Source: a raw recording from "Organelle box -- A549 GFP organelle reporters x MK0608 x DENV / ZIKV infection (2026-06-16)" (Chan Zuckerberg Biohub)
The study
Live A549 human lung adenocarcinoma cells, each well carrying one GFP organelle marker and one mCherry virus reporter, are filmed with or without dengue or Zika virus, and with MK-0608 (an inhibitor of viral genome replication) or its solvent DMSO.

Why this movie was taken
It is one of 16 fields of the Zika virus plus 30 µM MK-0608 well; fields may overlap and are not independent replicates. Wells with DMSO and uninfected wells allow comparison. Top left: GFP-G3BP1, a stress granule marker (maximum projection, which may miss part of the cell depth). Top right: label-free phase, one plane. Bottom left: mCherry pAL17, a Zika translocation sensor; from general knowledge, such sensors are anchored in the endoplasmic reticulum and enter the nucleus once cut by the viral protease. Bottom right: merge, GFP green, mCherry magenta. Spinning-disk confocal, 0.353 µm per pixel, gamma 0.7, brightest parts can saturate. Four frames at 0, 6, 12 and 18 h; filming began a few hours after virus addition, dose not given. Cells may move, divide or detach unseen between frames. Bleaching, drift and focus are uncorrected.

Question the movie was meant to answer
With virus and MK-0608 present, do the distributions of G3BP1 and the sensor change over 18 h, and in which cells?

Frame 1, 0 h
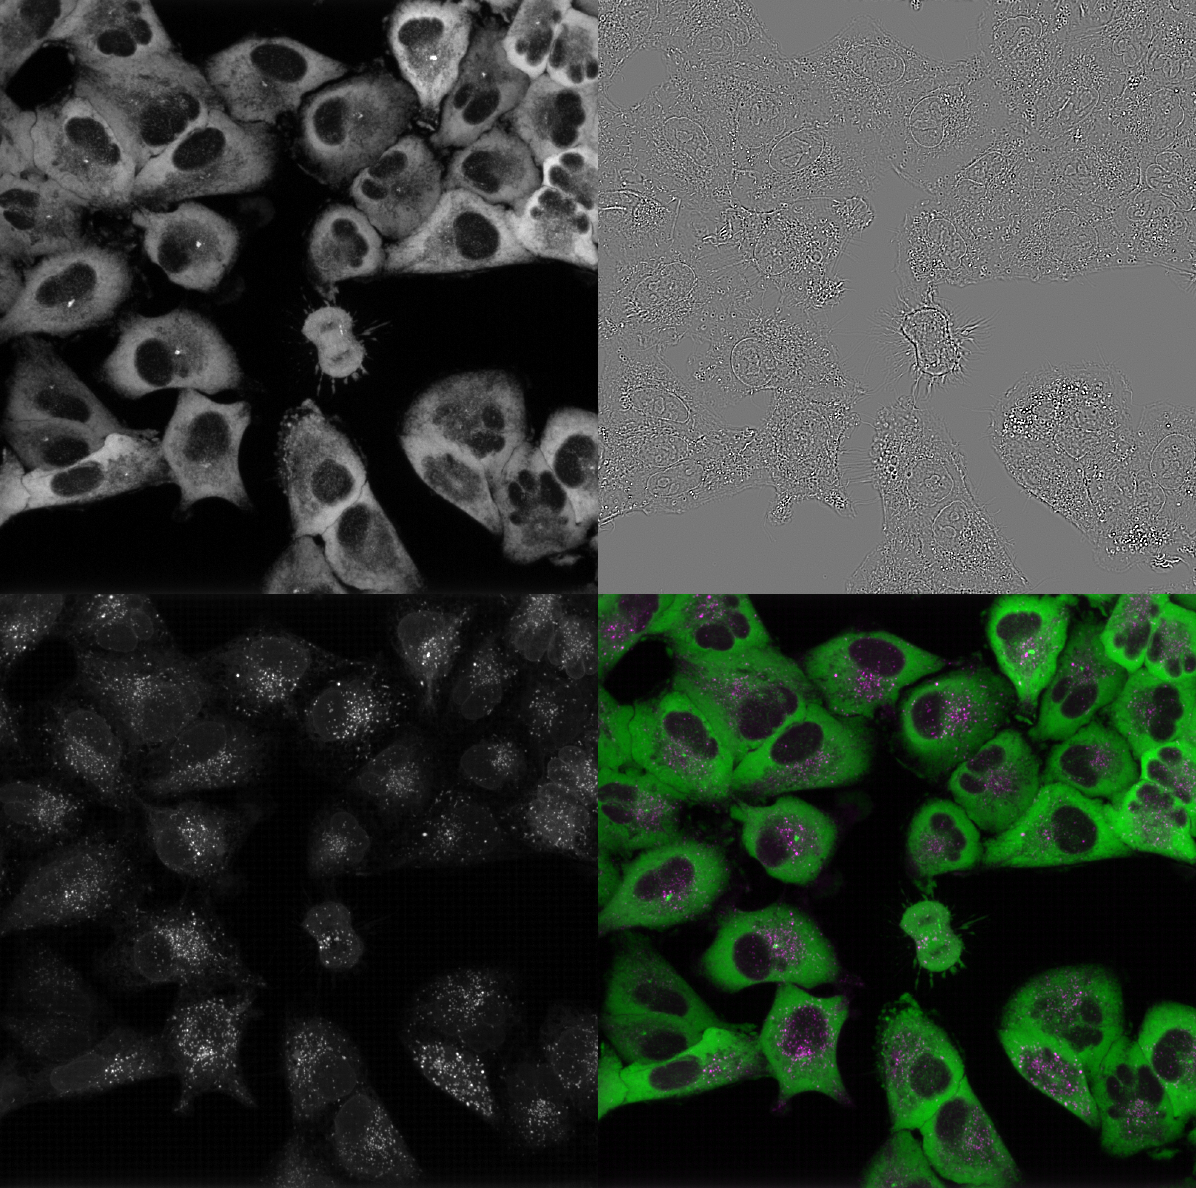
These A549 lung cells carry two reporters that address different steps of infection. G3BP1 is an RNA-binding protein that normally stays dispersed in the cytoplasm. When translation initiation stalls, it condenses with untranslated mRNPs into stress granules; in other work, Zika proteins often blunt this response. The pAL17 sensor should be held at the ER until the viral NS2B-NS3 protease cuts it and frees mCherry to enter the nucleus. Because the incoming genome can be translated before it is copied, MK-0608, which blocks RNA synthesis, should limit protease build-up rather than prevent entry. The film therefore asks whether any cell still makes enough protease to relocate the sensor, or assembles granules.

At this first time point, hours after virus addition, the cells show little sign of either response. G3BP1 fills the cytoplasm and is excluded from nuclei, several of them lobed; some cells have one or two bright juxtanuclear foci, unlike the many scattered granules of a typical stress response. The sensor is mostly in perinuclear puncta, possibly vesicles or lysosomes holding mCherry, over a faint haze that includes nuclei, so weak nuclear signal is the baseline here. One rounded cell, pinched at its middle and held by retraction fibres, is dividing, so the culture is still proliferating.

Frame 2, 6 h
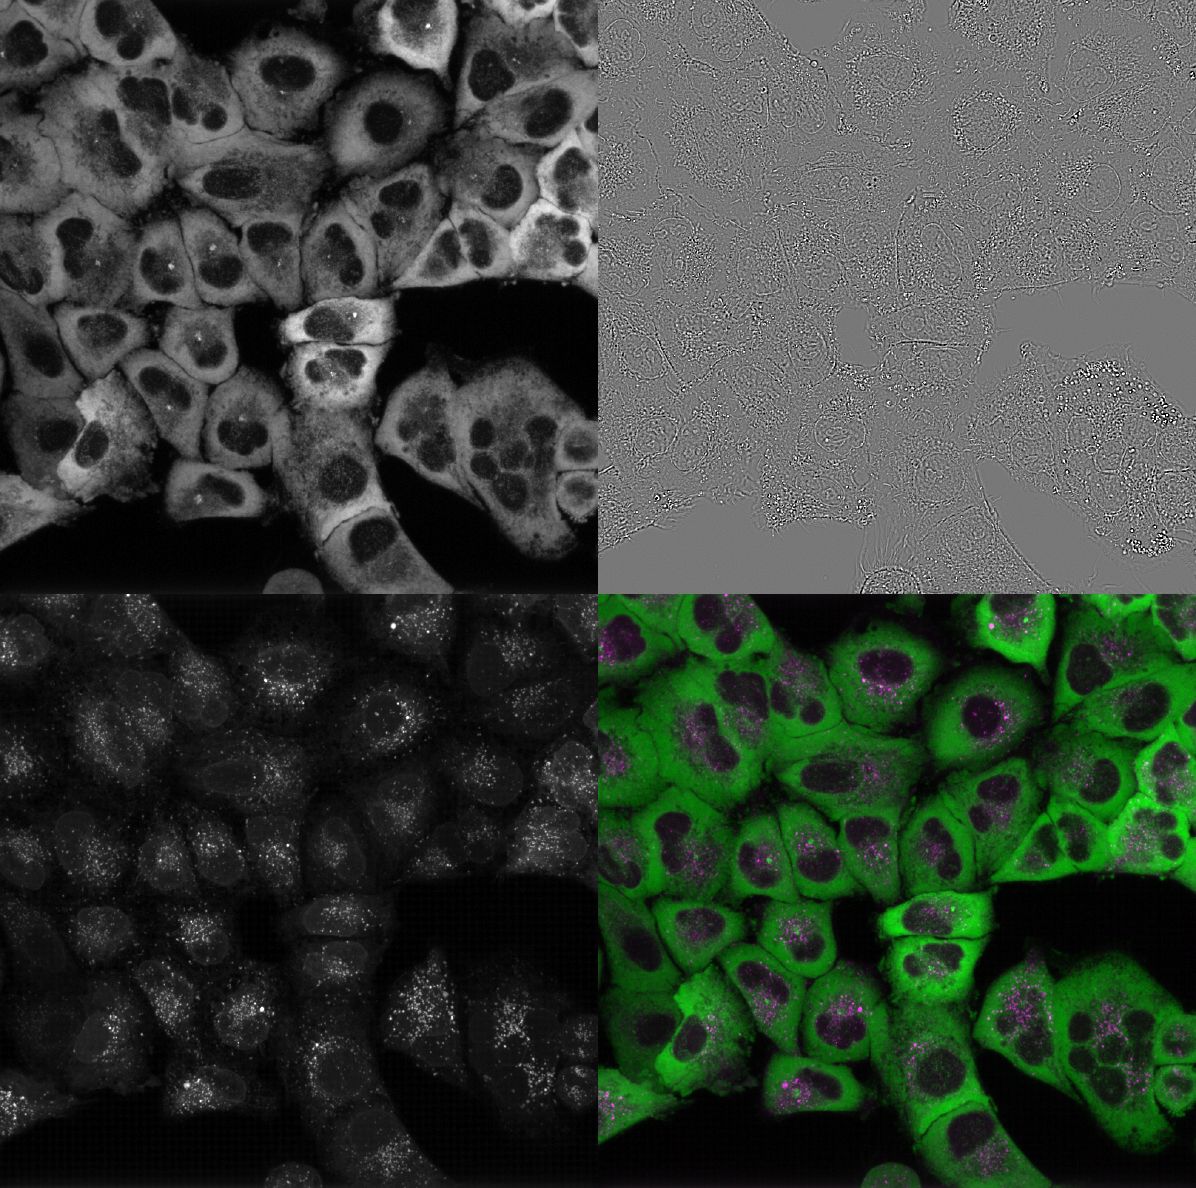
The cells keep dividing and spreading, with no clear response in either reporter. Where the pinched cell was dividing, two flattened cells now lie side by side along a straight border. They are most likely its daughters, now re-adhered with re-formed nuclei that exclude G3BP1. A second pair of small cells meets along a straight border beside the giant cell, and another rounded cell holds on by retraction fibres. Division and migration have closed much of the open space, and many cells are hard to match across six hours.

The giant multinucleate cell is new. At 0 h its place held two neighbours separated by a visible border, each with several nuclear bodies, its own cluster of sensor puncta and its own patch of refractile droplets. Now one continuous cytoplasm holds the nuclear bodies, with two puncta clusters and droplet patches at both ends, so the two have probably fused, although a border hidden by overlap is possible.

G3BP1 stays dispersed, and the one or two juxtanuclear foci persist in some cells without multiplying, which argues against widespread stress granule assembly at this moment. Granules that formed and dissolved between frames would be missed. The sensor remains in perinuclear puncta, and no nucleus clearly fills with mCherry above the baseline haze. Protease activity is therefore undetected, as MK-0608 would predict, but uninfected cells or too early a stage of infection would look the same.

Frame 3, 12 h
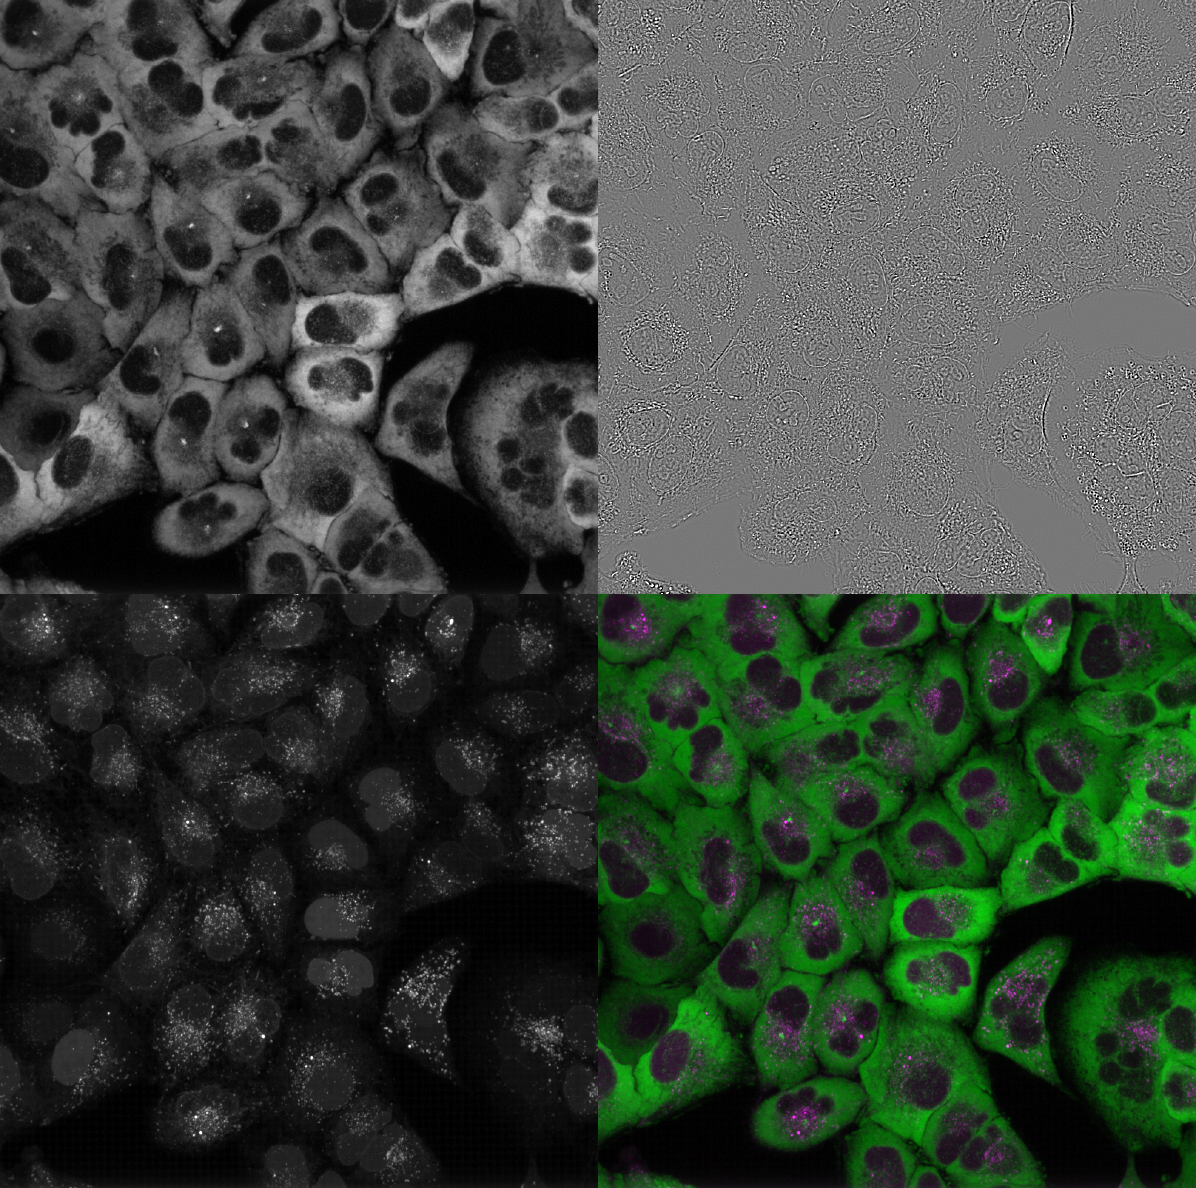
A subset of cells now holds sensor mCherry in the nucleus, the first change in the direction the reporter is designed to show. In the two probable daughters beside the gap, nuclei that barely stood out at 6 h are now filled evenly, about twice as bright as before and well above their cytoplasm. The cell just above them, a binucleate or lobed neighbour and a G3BP1-bright cell at the edge of the other gap look similar. Many other nuclei are only faintly brighter, and those of the giant multinucleate cell stay dark. Its two clusters of puncta have become one, as expected if two fused cells now share one cytoplasm.

Protease made from incoming or residually replicated genomes could free this mCherry, and sisters could share an infected mother. Sensor build-up or leak with time is a weaker explanation, because nuclei in uninfected fields, with or without MK-0608, show no comparable rise by 12 h. In an infected field without the drug, nuclear filling is already much commoner at this time, so this subset fits slowed or incomplete infection under MK-0608 rather than a complete block; different wells and fields limit that comparison.

Puncta persist, so most punctate mCherry has not relocated. G3BP1 remains dispersed with the same few juxtanuclear foci, so nuclear mCherry appears without visible stress granules. The sheet keeps filling in.

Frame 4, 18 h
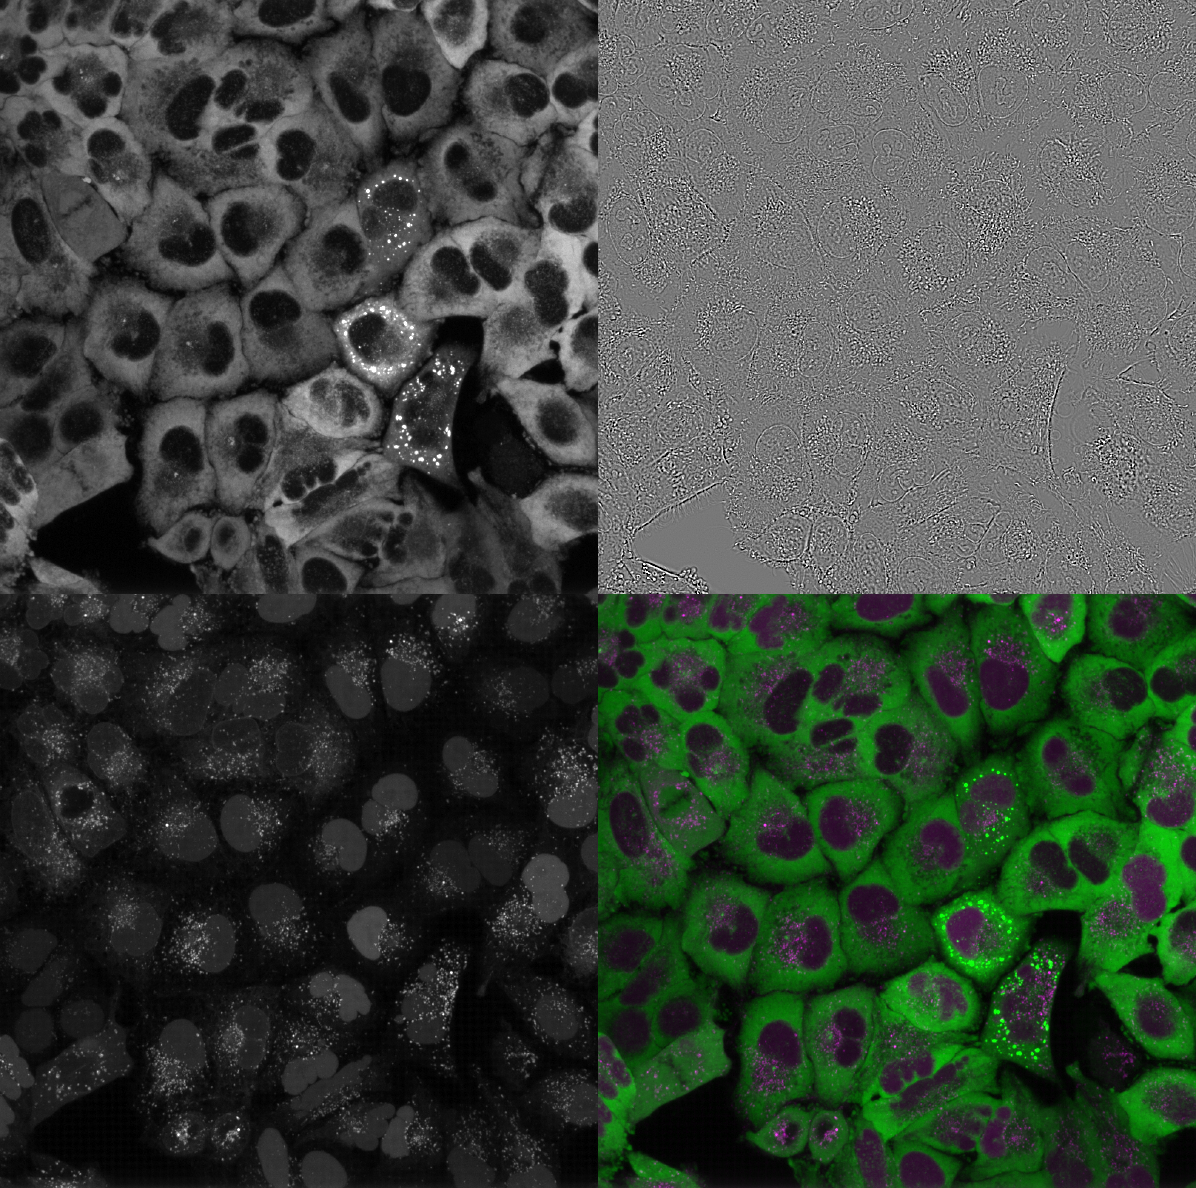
Three neighbouring cells have now assembled stress granules: scattered bright G3BP1 foci fill cytoplasm that was smooth at 12 h, and the diffuse signal has dimmed in the wedge-shaped cell beside the gap, as expected if existing G3BP1 condensed. This suggests translation initiation stalled locally, perhaps through PKR sensing viral RNA; in other work, Zika triggers PKR-dependent eIF2α phosphorylation in A549 cells late, after 12 h (PMC10653888). Drug or crowding alone is less likely, since uninfected fields with or without MK-0608 show no such granules at 18 h.

Nuclear mCherry has risen in many more cells, including all three with granules. Two of these, probably the upper daughter and the lobed-nucleus neighbour, were already in the 12 h nuclear subset; the wedge cell's nuclei have brightened since 12 h and now fill evenly, though less brightly than the daughter's. The likely sister and most other nuclear-positive cells lack granules, so protease readout does not predict granules cell by cell. Uninfected fields show no matching nuclear rise, which favours spreading protease activity over sensor build-up and leak.

Division continues. In two cells G3BP1 fills the whole cell around a thin dark band, probably a metaphase chromosome plate, and with no nuclear envelope their sensor cannot be read. A pair of small, probably new daughters lies near the other gap. The giant multinucleate cell is no longer recognisable. A granular body with almost no G3BP1 lies nearby, possibly its dying remnant, while neighbours spread into the gap.

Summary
Two reporters read different parts of infection in these A549 cells. The sensor should release mCherry into the nucleus when Zika protease cuts it at the ER, and G3BP1 condenses into stress granules when translation initiation stalls. MK-0608 should limit protease by blocking genome copying, though incoming RNA can still be translated.

At 0 and 6 h, G3BP1 was diffuse apart from one or two juxtanuclear foci in some cells, and mCherry sat mainly in perinuclear puncta. A cell dividing at 0 h had probably become two adherent daughters by 6 h, two other neighbours had probably fused into a giant cell, and the sheet filled in. At 12 h, a subset of nuclei, including those of both probable daughters, had filled with mCherry. By 18 h many more had, while puncta persisted and cells were still dividing. Only at 18 h did three neighbouring cells contain many G3BP1 granules, all with mCherry-filled nuclei. The giant cell was no longer recognisable. The sensor change therefore appeared earlier and more widely than granules, without showing that one caused the other.

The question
Both distributions change. Nuclear mCherry rises in a subset at 12 h and in many cells at 18 h, against the 0 and 6 h baseline. G3BP1 forms scattered granules in three adjacent cells at 18 h only. Their nuclei are filled, the wedge-shaped cell's less brightly, while most nuclear-positive cells lack granules.

Control fields help with the cause. Three uninfected fields, two with MK-0608 and one with DMSO, show no comparable nuclear rise or granules at 18 h, so drug, sensor build-up or crowding alone is unlikely. In an infected DMSO field, nuclear filling and granules are widespread by 12 h. Nuclei whose mCherry excess over the cytoplasm exceeds almost all uninfected nuclei make up about a quarter at 12 h and half at 18 h there. In this field they are 5% and 23%; in another field of the same well, 2% and 6%. This fits infection that is slowed or reduced, but not abolished, by MK-0608. In other work the same compound, as 7DMA, inhibits Zika with EC50 values of about 1 to 20 µM, depending on assay (PMC4862633), so some breakthrough at 30 µM is plausible. With one well per condition and few fields, the size of the drug effect is uncertain, and no stain identifies infected cells directly.

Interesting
The probable daughters had only baseline nuclear mCherry at 6 h, after their nuclei re-formed, but were filled at 12 h and brighter at 18 h. Mitotic mixing alone is thus an unlikely cause in this pair (moderate confidence, as identity is inferred). Filming every 10 minutes with a protease-dead sensor would test later cleavage against slow import.

One probable daughter seems to have granules at 18 h while its sister does not, though both nuclei are filled. Sisters may differ in viral RNA, PKR activity or granule timing, since granules can come and go (low to moderate confidence). Lineage tracking, then staining for double-stranded RNA and phosphorylated eIF2α, would separate these.

Many nuclei are lobed from 0 h, and uninfected wells show the same, so lobing is a trait of this culture rather than a viral effect (high confidence). The giant cell is different: two bordered, droplet-rich neighbours at 0 h became one cell at 6 h, and their two puncta clusters became one by 12 h. Cell fusion is the likeliest origin (moderate confidence), and its nuclei stayed free of mCherry at 12 h, so nothing links it to protease activity. A membrane dye with frequent frames would show whether the border really opened.

